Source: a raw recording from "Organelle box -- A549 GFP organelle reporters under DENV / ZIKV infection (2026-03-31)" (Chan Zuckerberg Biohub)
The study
Live A549 human lung adenocarcinoma cells, each well carrying one GFP-tagged organelle marker, were imaged in 3D every 6 h on a spinning-disk confocal in two uninfected wells, one Dengue-virus well and one Zika-virus well. The collection allows organelles and cell shape to be compared across these conditions.

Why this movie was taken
It is one of 17 uninfected control fields with this marker (wells A2 and B2; this one is B2). Nobody chose it for what it shows, and it may be uneventful. Two grey panels show the same field. Left: GFP-tagged TOMM20, marking the mitochondrial outer membrane, as a maximum projection that may not span the whole cell depth (gamma 0.7, fixed contrast; the brightest parts can saturate). Right: label-free phase, one plane, reconstructed from brightfield. Scale 0.352 µm per pixel. There are only 4 frames, at 0, 6, 12 and 18 h after the first, so cells can move, divide or detach unseen between frames. In the infected wells, filming began a few hours after virus was added; this well received none. Bleaching, drift and focus are not corrected. Fields of one well may overlap and are not independent replicates.

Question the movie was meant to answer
Without virus, what do the TOMM20 signal and the cells look like over 18 h, and does anything change, as a baseline for the infected wells?

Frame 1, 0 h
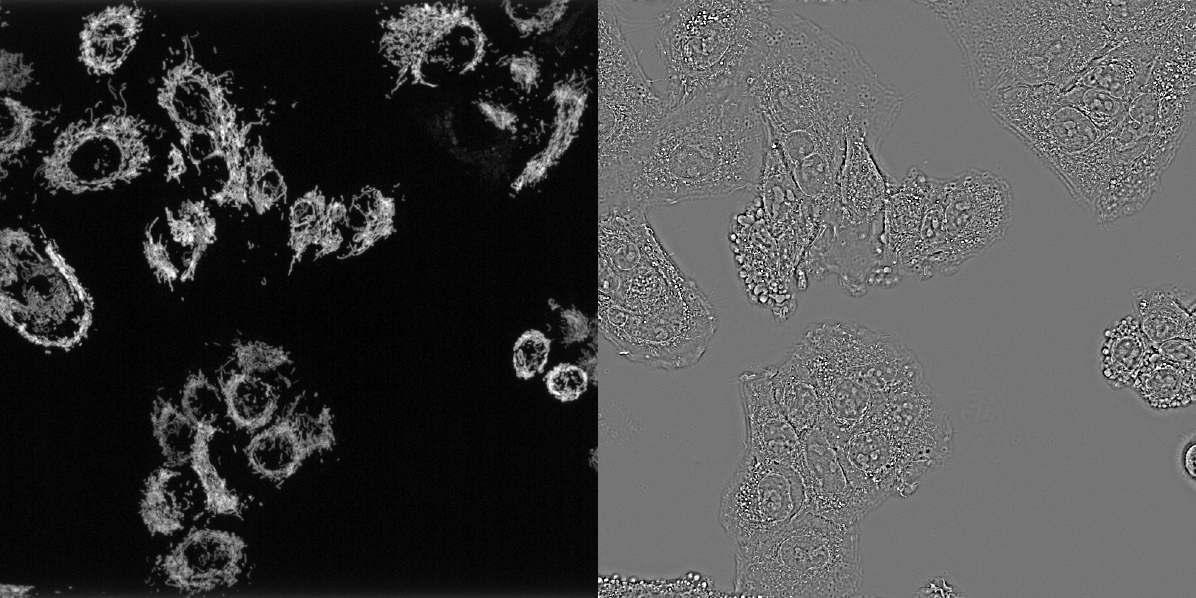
These A549 cells grow as flat epithelial islands, and GFP-TOMM20 outlines their mitochondria. TOMM20 is a receptor of the outer-membrane import complex, so the signal reports where mitochondria are and what shape they take, not their membrane potential or respiration. From other work, mitofusins and OPA1 fuse mitochondria, DRP1 divides them, and microtubule motors spread them out. Dengue and Zika have been reported to shift that balance toward elongation or fragmentation, depending on virus and cell type; this virus-free well shows how much cells vary without infection.

At the start most cells look healthy and spread. Mitochondria crowd around dark nuclei as dense, mostly tubular networks, with a few long threads and short pieces reaching outward, while the thin lamellae seen in phase are nearly empty of them. This fits organelles gathered around the microtubule-organizing centre and thick cell body. TOMM20 brightness differs between neighbours, and one upper-right cell is barely labelled, probably through uneven expression or because part of it lies outside the projected depth.

Not every cell is relaxed: one edge of the central island carries bubble-like protrusions, and a small compact group at the far right is rounded and blebby, with mitochondria packed into tight rings. Stress, poor attachment or early death could explain this; one frame cannot distinguish them.

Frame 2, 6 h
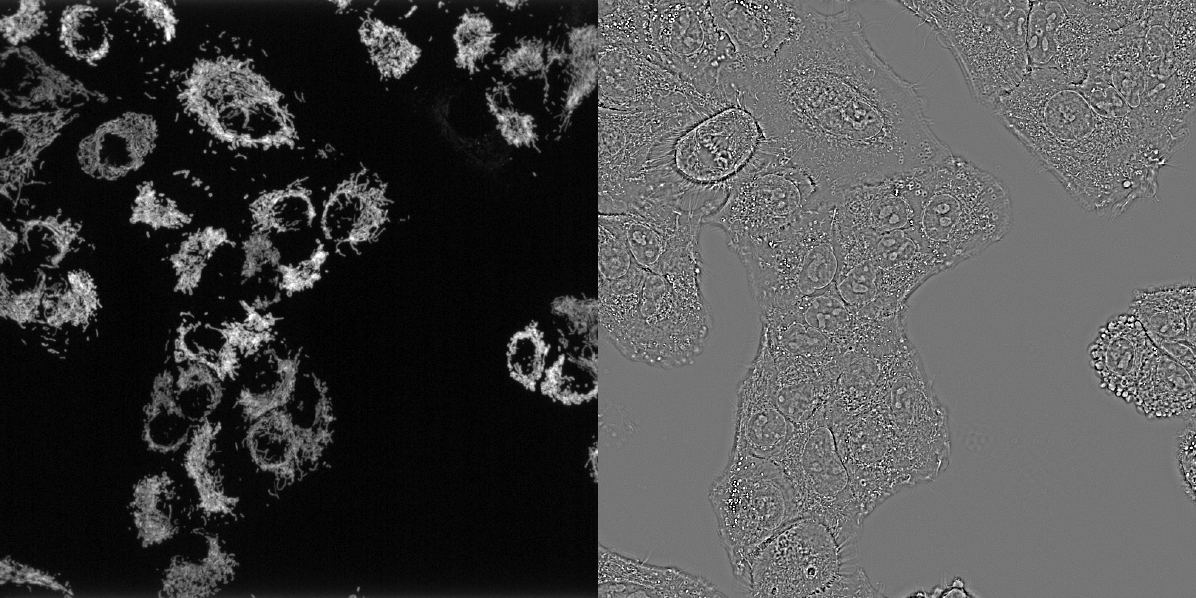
The epithelium is closing up and dividing. The central and lower islands, separate at 0 h, are now one continuous sheet, with spread cells and tubular mitochondria filling the former gap; cells cover about 60% of the field, up from about 52%. Cell spreading and migration, perhaps with division, probably did this. The central island's blebbing edge is gone, so stress or weak attachment that cells recovered from now looks likelier there than early death, though loss of the blebbing cells between frames cannot be excluded. The far-right group still blebs but keeps organized mitochondria.

In the upper-left sheet, one cell has rounded up on retraction fibres, with no clear nuclear outline and what looks like a central chromosome plate, so it is probably in metaphase. Its mitochondria are wound around a clear centre, as expected if the spindle excludes them. In other cells CDK1 activates DRP1 at mitosis (PMC8595210), but extensive fragmentation is not obvious here. At the bottom of the lower island a second cell has drawn in, with a sharp border, retraction fibres and no clear nuclear outline where a flat cell with an interphase nucleus lay at 0 h. It is probably entering mitosis too, though its stage is unclear, and its mitochondria look shorter and more broken up.

Elsewhere networks stay perinuclear and tubular, with scattered short pieces outside: uninfected cells already vary in mitochondrial shape and brightness.

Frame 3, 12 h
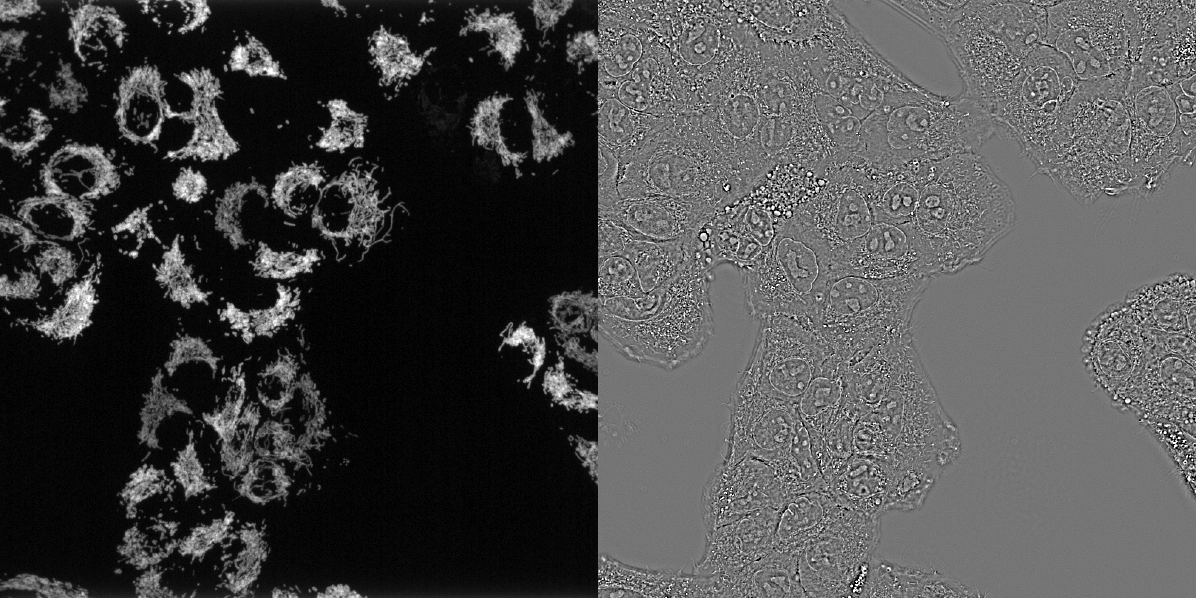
The uninfected epithelium keeps joining up: the upper-left sheet now touches the upper-right island, leaving a narrowing wedge of bare substrate above the bridge that runs out of the field. Cell spreading and migration probably drove this, with division adding cells. The metaphase-like cell is gone, and two flattened neighbours with interphase nuclei and perinuclear mitochondrial networks lie near its place. They are plausible daughters, although the six-hour interval hides the division itself. Flat cells with interphase nuclei also fill the place of the cell that had rounded at the bottom of the lower island.

The far-right group has flattened and blebs less, and one tight mitochondrial ring has opened into a looser mass with threads. That favours incomplete spreading or recoverable stress over early death. A new patch of bubbles and granules has appeared where the upper-left and central sheets meet. One compact, radially tufted ball of mitochondria sits inside it, and a sparse group of short pieces lies beside small, tightly packed nuclei at its edge, suggesting local stress, rounding or possibly death.

At the central island's outer edge, one cell extends unusually long mitochondrial threads, while most neighbours keep compact tubular networks. Elongated and fragmented forms thus coexist here without virus, with no field-wide shift.

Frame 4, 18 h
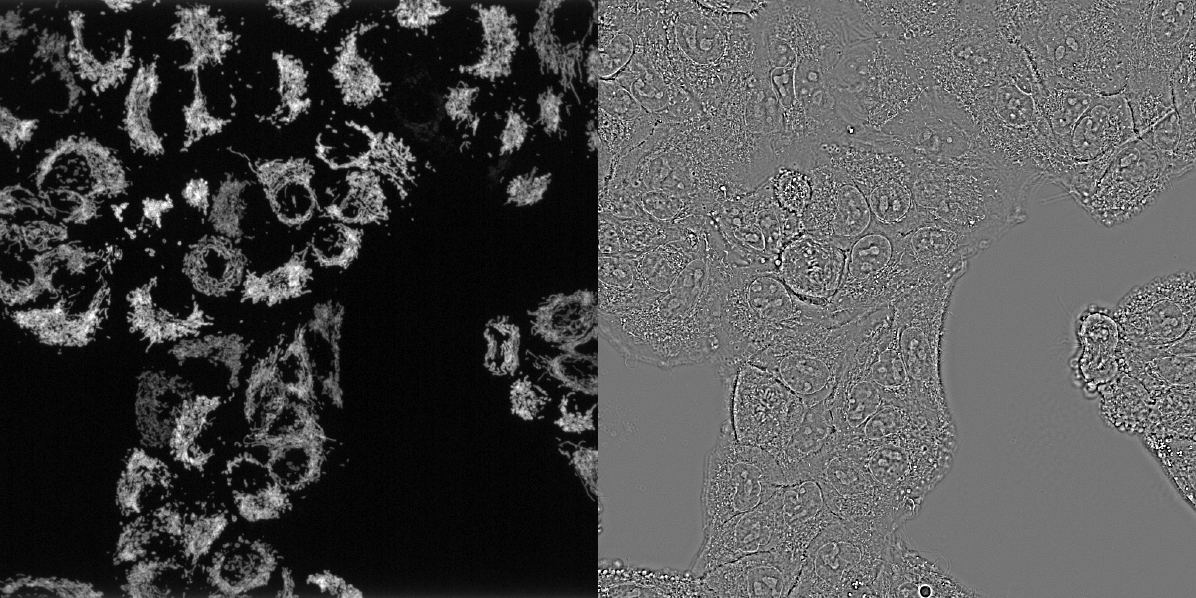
Division is now the clearest activity in this uninfected epithelium, with three probable mitotic cells at different stages. At the edge of the far-right group, a cell has become a waisted dumbbell with a condensed chromosome mass in each half, blebs mainly toward its two ends and mitochondria lining the cortex along its length. It is probably in late anaphase or early cytokinesis; in other cells the poles lose cortical actin at this stage (PMC8065111), which could favour such blebs, so this need not be renewed stress. In the central sheet, one cell has rounded up with a sharp border and no clear nuclear outline, and its tubular mitochondria form a ring around a clear centre holding dense material, probably prometaphase or metaphase. In the lower part of the sheet, a larger, faintly labelled cell shows a rosette of dense material without a nuclear outline, probably prometaphase, and its mitochondria look like short pieces.

The sheet is also still spreading, covering about 72% of the field against about 65% at 12 h. The wedge-shaped gap above the bridge has closed within view, and the notch between the upper-left and central sheets has partly filled; bare areas remain on both sides of the lower sheet, and the far-right group is still separate. The bubbling at the sheet junction has largely subsided, but a small granular round cell and compact, bright mitochondrial clumps persist there, favouring local injury or death over full recovery. The 12 h spray of long threads is no longer evident.

Across 18 h, mitochondrial shape varies by cell and time, without an obvious field-wide shift in TOMM20 brightness or network form.

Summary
These A549 cells form an epithelium that spreads, divides and merges while each cell keeps its mitochondria gathered around the nucleus. GFP-TOMM20 outlines the organelles; fusion, fission and microtubule transport, known from other work, set their shape. At 0 h several islands were separate, with mostly tubular perinuclear networks and nearly empty lamellae. By 6 h the central and lower islands had merged, one upper-left cell was probably in metaphase and a second, at the bottom of the lower island, was rounding. By 12 h both had been replaced by flat cells, including plausible daughters; a bridge reached the upper-right island, and one edge cell carried unusually long mitochondrial threads. By 18 h the gap above the bridge had closed within view, and three cells were probably in mitosis, one of them a far-right cell with two chromosome masses and a narrowing waist. Cell cover rose from about 52% to 72% of the field. Spreading, migration and division together best explain this, though their shares are unknown. Stress stayed local: the early blebbing edge was gone by 6 h, far-right cells flattened by 12 h, and bubbling at a sheet junction at 12 h left compact remnants.

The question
Largely yes, for this field. Without virus, all four frames show mostly tubular, perinuclear mitochondria, with short pieces and uneven TOMM20 brightness between cells. Mean brightness of the labelled mitochondria stays within about 4%, and a coarse count of free mitochondrial ends shows no steady trend. One upper-right cell is faint in every frame, so low expression is likelier than projection depth. What clearly changes is the epithelium: islands merge between 0 and 12 h, the gap above the bridge closes by 18 h, and TOMM20-positive area grows with cell cover. Two other uninfected fields, one from this well and one from the other, also fill in with steady brightness. Rounding, blebbing, compact mitochondrial clumps (12 and 18 h) and long threads (12 h) all occur here, so none alone indicates infection; mitotic cells especially should be set aside before scoring fragmentation. This matters because reports conflict: dengue blocked fusion in A549 cells but elongated mitochondria in Huh-7, and Zika fragmented them in retinal epithelium (PMC7381349). Infected wells should be compared at matched time and cell density. Six-hour gaps and projection hide division timing and small shifts.

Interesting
1. Mitotic mitochondria differ between cells. The metaphase-like cell at 6 h and the central rounded cell at 18 h keep connected-looking tubules around a clear centre, while the second rounding cell at 6 h and the rosette cell at 18 h show shorter pieces with more free ends. Stage or DRP1 activity could explain this, but dim signal and projection also affect apparent breaks. Confidence is moderate for spindle exclusion, low for the difference in fragmentation. Minute-scale 3D imaging with a DNA dye, with and without DRP1 inhibition, would test this.

2. In the upper-left sheet, a thin TOMM20-positive strand joins two mitochondrial masses at 12 h, and a similar one appears nearby at 18 h. Each lies beside or between closely set nuclei, so mitochondria squeezed past nuclei is the simplest reading; a late division bridge or an intercellular nanotube is not excluded. The strands are clear; their identity is not. Membrane and tubulin labels, with photoactivated mitochondria, would distinguish these.

3. Long threads fill one edge cell at 12 h and are not evident there at 18 h. Transient hyperfusion, perhaps from stress or cell-cycle stage, or reduced fission could explain them. Confidence is low because the cell's identity is uncertain. Frequent tracking with a cell-cycle reporter and fusion assays would test this.

